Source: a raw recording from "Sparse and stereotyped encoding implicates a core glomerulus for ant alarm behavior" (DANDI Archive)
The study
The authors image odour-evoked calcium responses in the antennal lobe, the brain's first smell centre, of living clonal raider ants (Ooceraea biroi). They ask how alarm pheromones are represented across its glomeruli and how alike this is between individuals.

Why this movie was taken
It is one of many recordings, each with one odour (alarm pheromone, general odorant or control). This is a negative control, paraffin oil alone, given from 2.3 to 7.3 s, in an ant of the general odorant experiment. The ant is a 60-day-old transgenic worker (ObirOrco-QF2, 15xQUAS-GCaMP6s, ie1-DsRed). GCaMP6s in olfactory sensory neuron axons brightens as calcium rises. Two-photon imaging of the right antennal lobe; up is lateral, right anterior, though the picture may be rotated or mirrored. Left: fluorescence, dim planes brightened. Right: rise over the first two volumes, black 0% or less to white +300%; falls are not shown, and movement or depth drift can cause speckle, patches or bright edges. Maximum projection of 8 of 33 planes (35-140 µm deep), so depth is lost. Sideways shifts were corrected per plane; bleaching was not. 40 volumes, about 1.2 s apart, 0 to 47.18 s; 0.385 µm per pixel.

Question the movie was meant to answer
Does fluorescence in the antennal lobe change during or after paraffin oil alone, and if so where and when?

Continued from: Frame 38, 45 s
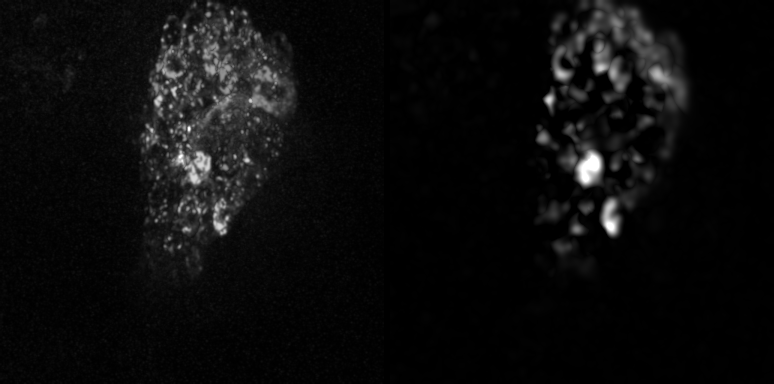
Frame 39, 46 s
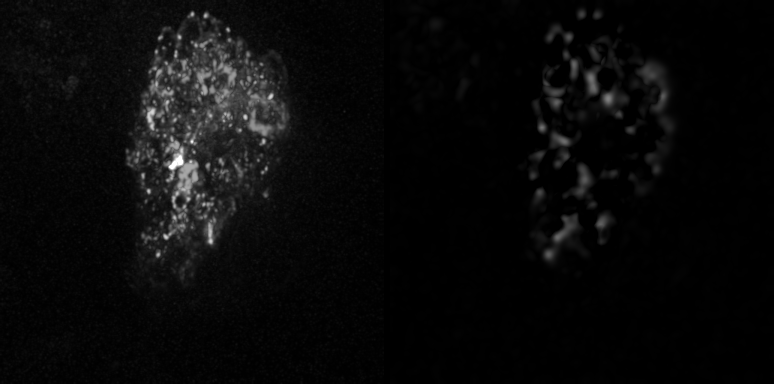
The lobe most likely slid back within one volume, about 39 s after the paraffin oil ended, to the partly displaced position it held at 33, 36 and 40 s, not to rest. The brightest cluster regained its compact form with the lobed patch and a ring beside it, the curved strand largely left view, and hollow outlines, probably glomerular rims, reappeared at the broad end. The outline also moved back toward the narrow end.

The rise at the patch vanished, and the one near the narrow end fell to a weak remnant as its C-shaped profile became a thin streak; about a tenth of each was left in place. That loss is fast for GCaMP6s after strong activity, and the change of shape suggests that the planes now cut a different part of that glomerulus. Any terminals that fired could have left the planes too.

This excursion filled only one volume, like that at 31 s, whereas those between lasted two. The pull, probably muscular or haemolymph-driven, therefore varies in duration, and this relaxation went further than at 44 s. The remaining weak crescents fit incomplete return. No separate olfactory response is evident.

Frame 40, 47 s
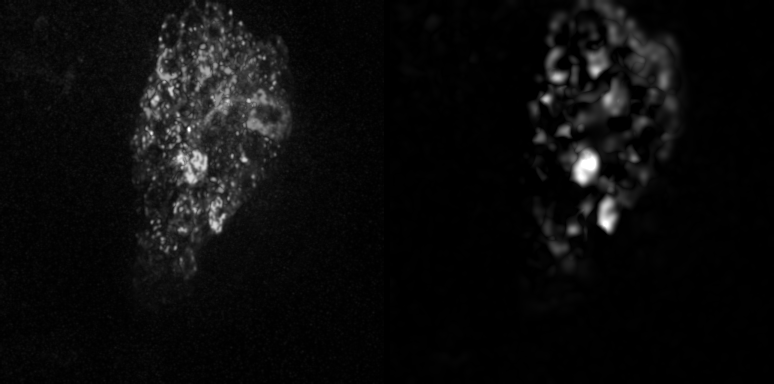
The lobe most likely swung into its large excursion for a sixth time within one volume, about 40 s after the paraffin oil ended. The broad, lumpy patch replaced the compact brightest cluster, the curved strand again leads to the hollow glomerulus on the opposite flank, and the streak near the narrow end reopened into its C-shaped profile. Both strong rises returned with this anatomy. Sensory terminals firing there could add brightness, but repeated coupling to displacement makes movement the simpler cause.

This visit began about 2.4 s after the last, as at 31 to 34 s, within the 2.4 to 3.6 s range of the earlier ones. The partial returns each filled one volume while excursions filled one or two, so the pull, probably muscular or haemolymph-driven, seems to vary mainly in how long it holds, though sampling could mislead.

The recording thus ends without a clear olfactory response during or after paraffin oil; small or brief ones could be hidden by the movement.

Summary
Olfactory sensory neurons carry odour signals from the antenna to glomeruli in the antennal lobe, where calcium entering their terminals brightens GCaMP6s. At 0 s their axons outlined a lobe close to rest. What followed was mostly movement of the lobe, probably driven by muscle or haemolymph pressure. Glomerular profiles were swapped for others at about 2–4 s and 7–10 s, near paraffin oil onset and offset, but again at 13, 18–22, 25–27 and 29–30 s, long after delivery. Between these episodes the resting anatomy returned and nearly all apparent rises vanished together.

From 31 s the lobe made larger excursions, at 31, 34–35, 38–39, 41–42, 45 and 47 s. Between most of them it returned only to about its earlier displaced position, never to rest. Two strong rises, beside the brightest cluster and near the narrow end, came and went with this anatomy; the second had already lit up in the earlier shifts. In four of five returns about a tenth or less of each rise stayed in place after 1.2 s, where GCaMP6s decay measured in solution at 20 °C should leave about a third (PMC5138832). This favours displacement over firing, although terminals could have left the imaged planes while still active.

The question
Fluorescence changed during and after paraffin oil, but no change can be assigned to an olfactory response. The movie answers the question partly. It argues well against a strong, sustained response: the map was almost empty at 6 s with the oil still on, and again near rest at 11–12, 16–17, 23–24 and 28 s. In an ethanol recording from this ant, by contrast, clear rises appeared at about 5 s, stayed in fixed places and took several seconds to fade. The 2–4 s rises came before that, so they are unlikely to be an odour response. Small or brief responses cannot be excluded, especially at 7–10 s, when the lobe was displaced. The strongest rises (31, 34, 41 and 47 s) began about 24 s after the oil and followed anatomical swaps. Inhibition is untested, because the map hides falls, resting fluorescence had dropped by about a tenth by 28 s, probably through bleaching, and many planes are absent.

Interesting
1. The brain moved repeatedly, then changed regime near 31 s to larger excursions with incomplete relaxation. A muscle, gut or haemolymph pump may drive this, perhaps more strongly as the ant becomes aroused. Two other control ants also showed a burst of apparent rises in the first volume of oil, so delivery may trigger some movement, although most shifts here came without it. I am confident about movement, but not its cause. Faster imaging with a calcium-independent label, muscle recording and video of the ant, with and without airflow, would test it.

2. Several glomeruli looked hollow (25 s), and one flank glomerulus formed rings and arcs (34 and 47 s). In honeybees sensory terminals fill the glomerular rim and leave the core to other neurons (PMC3807565); I am moderately sure the same holds here. Still, high-resolution stacks with synaptic and projection-neuron labels would test it.

3. The two strongest sites revisited the same anatomy, including a C-shaped profile near the narrow end at 47 s. They are probably densely innervated glomeruli entering view, but spontaneous firing could contribute; I favour displacement moderately. Volumetric tracking with a second, calcium-insensitive fluorophore in the same axons would separate them.

